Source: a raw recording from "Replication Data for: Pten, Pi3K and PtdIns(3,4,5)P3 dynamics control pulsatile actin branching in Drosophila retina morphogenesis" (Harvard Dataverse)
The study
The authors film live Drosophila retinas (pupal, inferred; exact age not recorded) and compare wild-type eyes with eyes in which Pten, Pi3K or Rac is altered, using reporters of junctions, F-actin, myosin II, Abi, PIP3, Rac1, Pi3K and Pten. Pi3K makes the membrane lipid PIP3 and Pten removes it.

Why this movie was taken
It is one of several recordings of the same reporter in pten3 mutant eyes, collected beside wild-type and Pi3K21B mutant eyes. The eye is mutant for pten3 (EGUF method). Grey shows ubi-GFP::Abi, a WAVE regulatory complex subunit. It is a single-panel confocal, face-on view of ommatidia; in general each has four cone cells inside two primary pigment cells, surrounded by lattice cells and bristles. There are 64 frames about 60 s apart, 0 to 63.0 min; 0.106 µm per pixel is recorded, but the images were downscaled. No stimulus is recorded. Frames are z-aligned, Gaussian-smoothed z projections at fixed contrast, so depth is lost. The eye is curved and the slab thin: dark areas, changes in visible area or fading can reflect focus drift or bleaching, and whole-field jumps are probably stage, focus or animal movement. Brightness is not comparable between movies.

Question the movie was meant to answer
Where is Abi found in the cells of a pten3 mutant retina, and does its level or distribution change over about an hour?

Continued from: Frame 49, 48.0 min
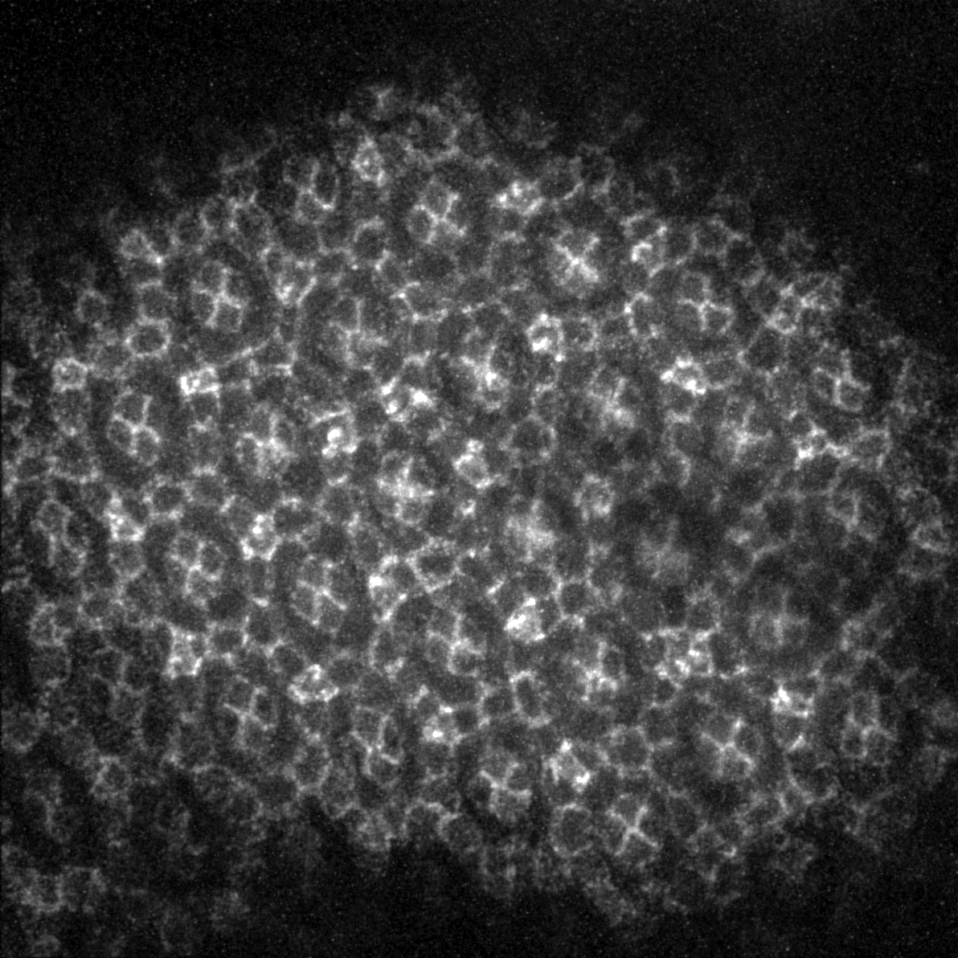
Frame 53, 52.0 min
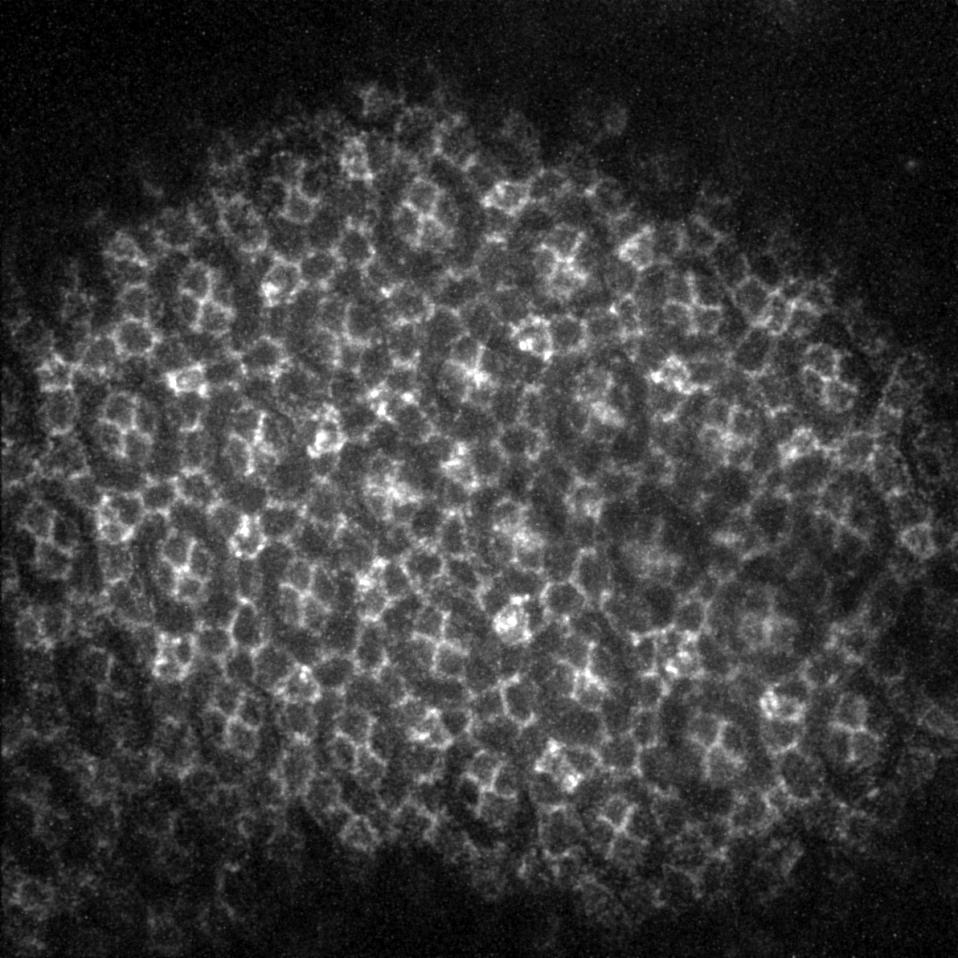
The pten3 mutant retina keeps Abi at the same cell borders, cone-cell contacts and bristle groups, with no clear neighbour exchange or net change as the sheet drifts slightly. The cone cells again change in opposite directions: the central quartet's cross dissolves into a hazy patch by 51 to 52 min, while a quartet just below the centre gains a clean cross. Shifting depth and tilt on the dome still explain this better than WAVE moving between ommatidia.

The ring-shaped bristle group's broken rim closes again from 50 min, with the Abi-rich core lying against its lower-left side before looking more enclosed at 52 min. The rim's thinning at 48 min was therefore reversible. The group below and left keeps its ring in most frames, though its inner spot is less distinct by the end. Another, below the centre, opens from a solid Abi patch into a rounded profile with a bright interior. This resembles a socket around a shaft, but tightly packed membranes coming into view could look the same.

The small lattice cell that widened by 48 min gives back more than half of that gain by 52 min, so its expansion was a pulse rather than steady growth.

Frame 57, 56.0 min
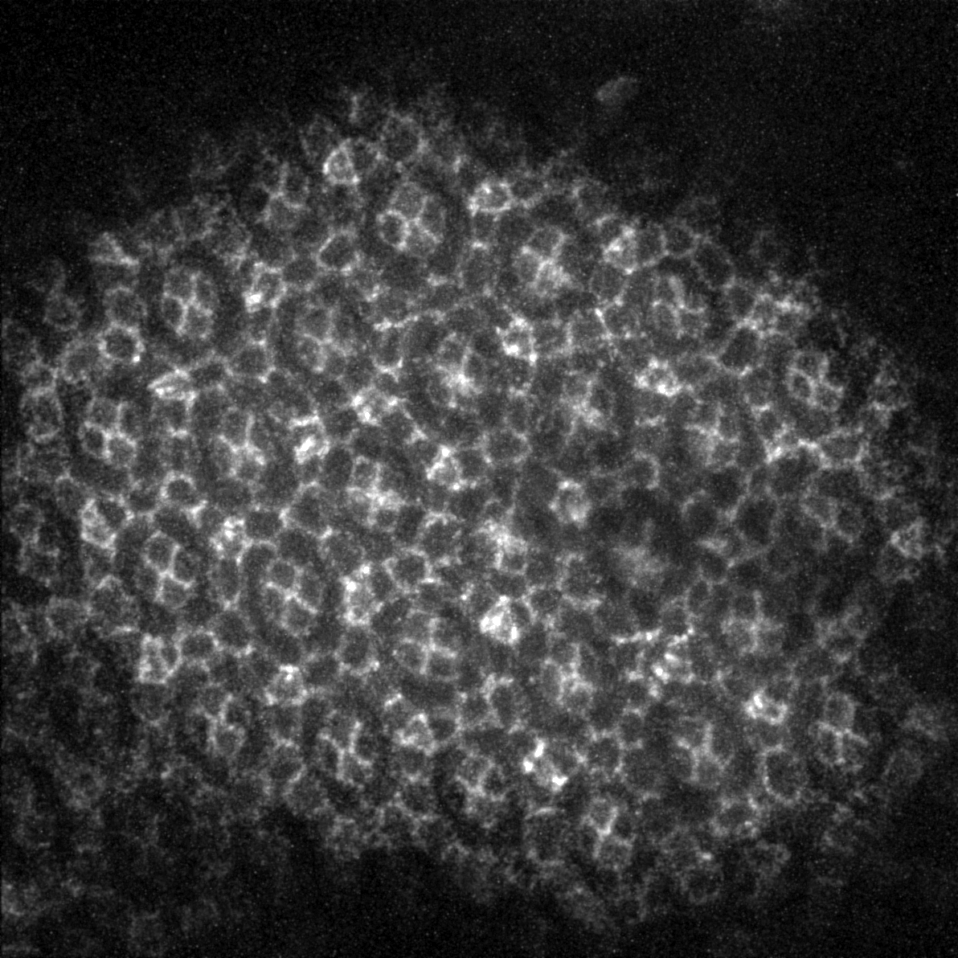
The pten3 mutant retina keeps Abi at the same borders, cone-cell contacts and bristle groups as the sheet drifts, with no clear neighbour exchange or net change. The central quartet's hazy patch resolves into a cross and outlined cells by 55 to 56 min. The lower of the two long-hazy quartets to its right also gains a cross, while the upper one stays blurred. This supports the view that those cone cells had Abi at their contacts all along, outside the sampled depth.

The ring-shaped bristle group closes into a ragged patch by 54 min, so its core is not separately visible in every frame; a bright core with a partial rim returns at 56 min. The group below and left shows a spot inside a ring at 54 to 55 min, and the spot remains at 56 min as the ring fades and becomes beaded.

Beside a bristle group toward the lower right, the beaded Abi border along its upper side, already visible at 52 to 53 min, sharpens into a thin, straight, bright line by 54 min and persists. Aligned cell borders in better focus or gaining Abi would explain it; a bristle shaft lying along the surface is less likely.

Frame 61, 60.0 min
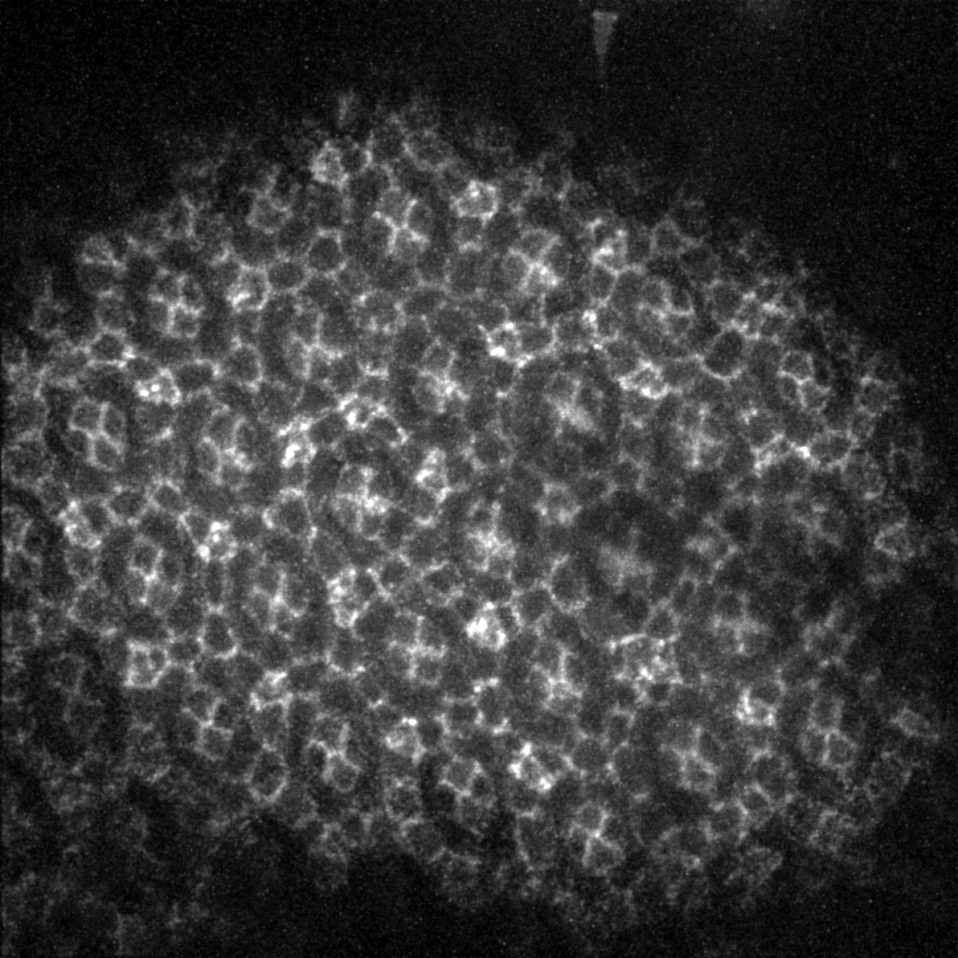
The pten3 mutant retina keeps Abi at the same borders, cone-cell contacts and bristle groups as the sheet drifts, with no clear neighbour exchange or net Abi change. Two adjacent quartets in the left half, sharply outlined at 56 min, soften only slightly by 60 min, whereas a quartet near the upper rim and one near the left rim keep clear crosses. Small, patchy differences like these still fit tilt and depth on the dome better than WAVE leaving some cone-cell contacts.

A bristle group near the left rim changes from an elongated patch into a rounded cluster with an Abi-rich spot, visible from 58 to 60 min. Another below it holds a spot inside its ring from 57 to 60 min, while Abi brightens along one lower side of the ring. Two groups with a core inside a rim are what paired shaft and socket cells would show, but without markers they do not prove it.

The beaded Abi line in the lower right stays continuous with the upper outline of its bristle group and with the rounded cell above it, as aligned cell borders would.

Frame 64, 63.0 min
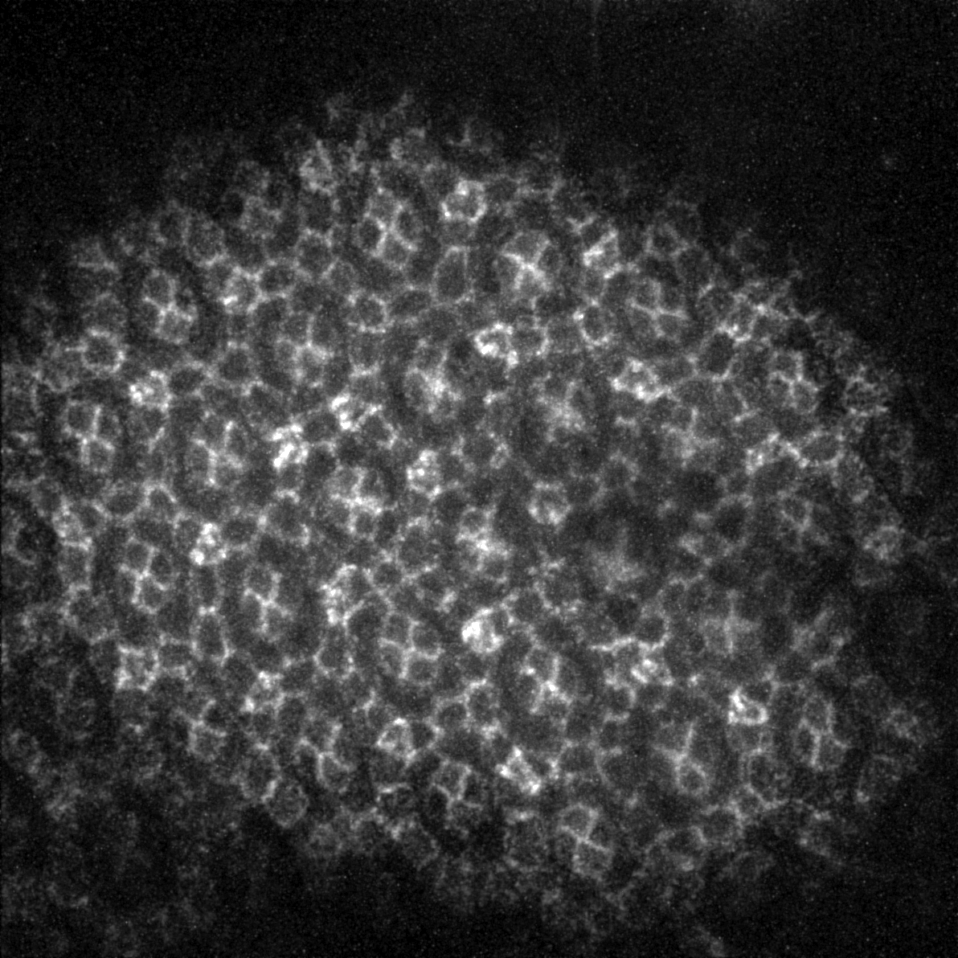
The pten3 mutant retina ends the hour with Abi still at lattice borders, cone-cell contacts and bristle groups, and with no clear neighbour exchange. Several quartets in the lower left half and one near the upper rim sharpen into clean crosses by 63 min, while the upper of the long-hazy pair right of centre stays blurred. Shifting depth again explains this better than WAVE recruitment.

The bristle group below and left of the central quartet keeps a spot within its rim, whereas one farther left loses its ring-and-spot form for a patch of puncta, so the shaft-in-socket reading remains unproven. The beaded line in the lower right still follows cell borders.

Across the movie, Abi's distribution is steady at tissue scale. In the left-centre tissue, borders and interiors have both dimmed by about a tenth since the early minutes, as bleaching or slow defocus would do. Steadiness of the whole hides local activity: single lattice cells narrowed and widened, and at least one contact gained and lost Abi within about ten minutes. Nor does it mean Pten loss has no effect, since Abi could have shifted before filming.

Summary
The WAVE complex, which contains Abi, drives Arp2/3 to build branched actin at cell contacts, where protrusive actin and myosin II can lengthen and shorten them. Pi3K makes PIP3, which with active Rac can promote WAVE activity. Pten removes PIP3, so it is expected to be high here, though neither PIP3 nor actin was imaged.

From 0 to 63 min, the pten3 mutant retina kept Abi at lattice-cell borders, at the crosses where four cone cells meet, and most strongly in compact clusters, probably bristle groups. Primary pigment cells stayed comparatively dark. The sheet drifted and jumped as a whole at 4, 25 and 44 min. Cone-cell crosses blurred together at the first jump and then became slowly clearer in most quartets, with small local reversals, as expected when a domed eye moves and tilts through a thin slab. One bristle group held an Abi-rich core from 0 to about 52 min while its rim opened and closed.

Under this steady pattern, individual lattice cells changed apical size. One narrowed by about a third from 8 to 21 min and recovered by about 37 min; another roughly doubled by 48 min, then shrank by a third. Size changes in nearby cells were not correlated, which argues against focus as the main cause. I saw no clear neighbour exchange.

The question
Location is clear: Abi is enriched at cell borders, at cone-cell contacts and in presumed bristle groups, with dimmer interiors. At tissue scale there was no lasting redistribution. In the left-centre tissue, Abi at borders and in interiors fell together by about a tenth; a wild-type recording fell by a similar amount, so bleaching or slow defocus is the simplest cause. At single contacts Abi did change: one lattice contact gained about 40% relative to its surroundings from 17 to 25 min and lost most of it by 31 to 36 min, while nearby borders did not follow. Most of the minute-scale border flicker, however, is close to imaging noise.

Wild-type eyes filmed with the same reporter also carry Abi at lattice borders, cone-cell contacts and bristle groups, with hazier quartets at the crown of the dome. Losing Pten therefore does not move Abi to new sites. Whether it changes the amount, or the rate of pulses, cannot be judged, because ages are unrecorded and brightness is not comparable. Abi's position also does not report WAVE activity.

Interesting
1. Presumed bristle groups have the strongest Abi, some as a ring around a core (32 and 44 min). A shaft cell within its socket may carry extra WAVE. I am confident of the signal and moderately of the bristle reading: bristle cells also label brightly for E-cadherin (PMC2885982), so packed membrane may explain much of it. Normalising Abi to a membrane marker, with shaft and socket markers in full-depth stacks, would test this.

2. Lattice cells pulse in size, and Abi rises and falls at single contacts (17 to 36 min). WAVE may be recruited to contacts that are about to lengthen. I am fairly confident of the size changes, moderately of the Abi pulse, and have not shown that they are linked. Imaging Abi with a junction marker and correlating contact length with Abi, in age-matched wild-type and pten3 eyes, would test this.

3. The lattice looks many-celled and irregular. It could be young: in wild type, cone cells pass through a four-way vertex at about 24% of pupal development and have exchanged neighbours by 30% (PMC8180261), and about a third of lattice cells present at 24 h die over the next 12 h (PMC2885982). Or Pten loss could impair cell sorting or removal. I am fairly sure of the appearance but not the cause. Age-matched eyes, tracked for many hours with a junction marker, would separate these.

